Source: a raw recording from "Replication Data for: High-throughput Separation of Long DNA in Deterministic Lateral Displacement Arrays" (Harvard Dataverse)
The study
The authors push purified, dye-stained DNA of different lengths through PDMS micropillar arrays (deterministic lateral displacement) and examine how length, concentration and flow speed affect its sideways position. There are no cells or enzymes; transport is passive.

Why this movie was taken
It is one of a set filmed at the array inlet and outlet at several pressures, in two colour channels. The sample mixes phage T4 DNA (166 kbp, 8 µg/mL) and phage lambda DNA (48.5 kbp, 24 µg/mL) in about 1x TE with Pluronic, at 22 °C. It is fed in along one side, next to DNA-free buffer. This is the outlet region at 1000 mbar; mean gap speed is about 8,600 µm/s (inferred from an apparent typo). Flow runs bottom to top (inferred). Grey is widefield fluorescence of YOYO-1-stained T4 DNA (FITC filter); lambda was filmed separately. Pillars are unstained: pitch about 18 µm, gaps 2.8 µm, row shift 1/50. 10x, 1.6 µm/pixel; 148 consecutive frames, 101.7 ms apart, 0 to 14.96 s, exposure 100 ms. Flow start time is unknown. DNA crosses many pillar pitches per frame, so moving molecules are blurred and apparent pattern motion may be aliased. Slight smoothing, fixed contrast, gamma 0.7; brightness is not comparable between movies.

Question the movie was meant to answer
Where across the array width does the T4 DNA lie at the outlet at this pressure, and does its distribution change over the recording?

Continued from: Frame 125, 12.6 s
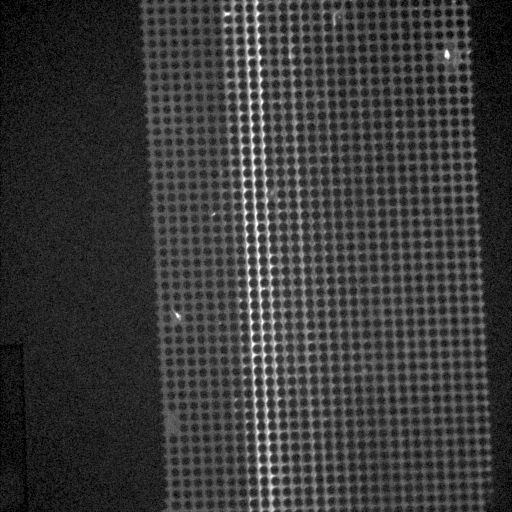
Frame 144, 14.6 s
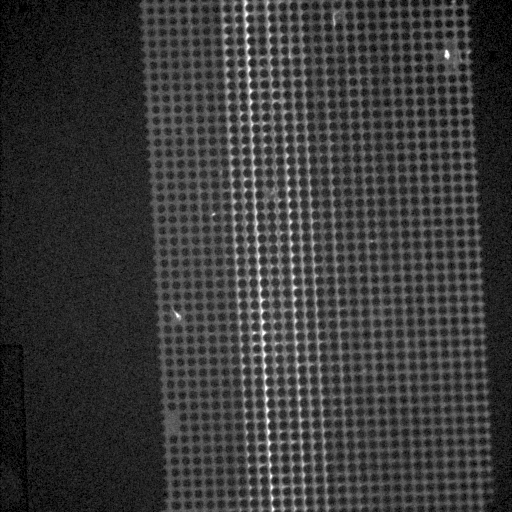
The T4 DNA stream widens, narrows and widens again, and near the end of the recording it still occupies about one quarter to one half of the array width, much as at the start. The two-lane stream gives way to five or six loaded lanes by 12.9 s. At 13.2 s, the strong load in the left-central lanes stops abruptly about a fifth of the field short of the outlet, probably where a dense parcel's front was when the exposure ended. A crosswise link there suggests a clump spanning lanes or a brief snag. Two or three lanes dominate from 13.6 to 14.2 s; by 14.6 s weaker signal is split between one main lane, the left-edge lane and lanes about three to its right.

The left edge stays within about a lane, so T4's mean exit position appears stable despite patchy arrival. Uneven supply and elastic disturbance remain unresolved.

The bright left-margin points seen at 12.6 s are gone by 12.9 s, so any snagging was brief; longer-held strands remain.

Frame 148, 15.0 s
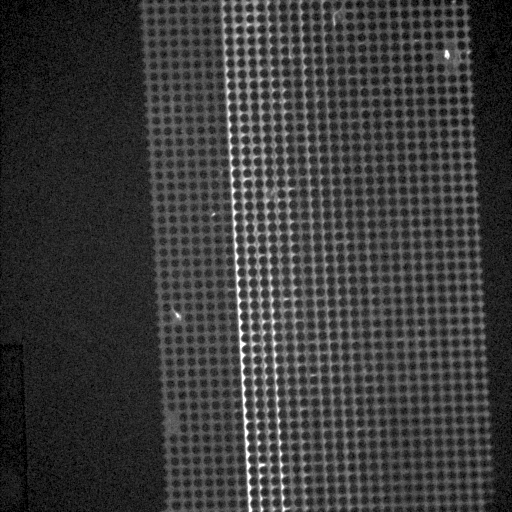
The T4 DNA swings across its usual exit range once more, and the recording ends with the load packed against the left margin. At 14.7 s the strongest upstream load shifts one to two lanes rightward. By 14.8 s the lane just inside the left edge has filled upstream, and at 14.9 s the left-edge lane itself brightens from the inlet side. By 15.0 s that lane carries the strongest YOYO-1 signal along the whole field, with two or three weaker lanes beside it upstream and faint signal spread much further right downstream.

The one-lane steps toward the edge again appear upstream first, too fast for bumping within this field, so redistribution probably occurred earlier. Although heavily loaded, the DNA stays inside the same edge, which suggests a stable transport boundary; its cause is not shown.

Crosswise flecks among the central lanes at 14.9–15.0 s are probably brief snags. Overall, T4's exit range holds without lasting drift, while loading fluctuates within fractions of a second; patchy supply and elastic disturbance remain unresolved.

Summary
Flow carries flexible T4 DNA passively through rows of pillars, each shifted by one-fiftieth of a pitch. Coils that behave as larger than a critical size should be bumped sideways, but fast shear may stretch T4 and change its effective size. From 0.0 to 15.0 s, most T4 stayed in one band with a left edge that moved only about a lane. Within it, the DNA was redistributed within fractions of a second: two lanes dominated at 3.1 s, about seven were loaded at 3.4 s, a concentrated pulse came at 6.1 s, several lanes shared the load at 9.3 s, and the left-edge lane dominated at 15.0 s. The pattern at the inlet side of the field reappeared at the outlet side one frame later in the same lanes (correlation 0.93), so changes were carried in from upstream and were too fast for bumping within this field. Dense clumps passed outside the band on its left (1.3, 6.3, 9.8 and 10.9 s), and some DNA was held on pillars, briefly or throughout; one strand held from the start let go at 11.7 s.

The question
At the outlet, T4 lies mainly from about one quarter to nearly half of the array width from the left wall, most heavily in the tenth of 30 lanes from that wall. The movie answers this position clearly: 0.0, 6.1, 9.3 and 15.0 s share nearly the same left edge. The distribution does change, in dominant lane, width and amount (compare 3.1, 9.3 and 15.0 s), but these changes reverse. The mean position fluctuated by about a third of a lane, with no detectable drift over 15 s. That part is answered only partly, because the recording is short and the flow start time is unknown. Without the inlet and the lambda view at this pressure, the movie cannot show how far T4 was displaced or whether it separated from lambda here. In companion recordings, T4 lies one to two lanes further left at 100 and 200 mbar and about three lanes further right at 3000 mbar, while lambda at 100 mbar emerges well to the right of T4. T4 is therefore probably bumped left, and less so at higher speed.

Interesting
First, T4 switches lanes in pulses inside a nearly fixed envelope. Neighbouring lanes fluctuate almost independently and the total load also varies by about 16%, so sideways shuffling of a steady stream is not enough. Similar patchiness in the slower 100 mbar recording favours DNA arriving in clumps or uneven parcels. Elastic disturbance is not excluded: DNA waves arise in pillar arrays and disturb this kind of sorting, but were described for concentrated DNA solutions, with 400 µg/mL tested (PMC10893274), against 32 µg/mL here. The fluctuation is certain, its cause is not. Diluting the DNA, adding tracer beads and filming faster at inlet and outlet would separate these.

Second, the left edge is sharp while the right is gradual and variable. If T4 is bumped left, the edge marks the most displaced DNA and the right side is a tail of less displaced DNA. The asymmetry is certain, its meaning is speculative. Matching inlet profiles, a lambda view at this pressure and bead controls would test it.

Third, DNA seems to hook on pillars and let go: a streak ended near a pillar at 3.9 s, and an arc sat there only from 4.0 to 4.3 s, fading steadily. Hooking could delay or break long DNA. I am moderately confident. High-magnification, short-exposure imaging and length analysis of collected DNA would test it.

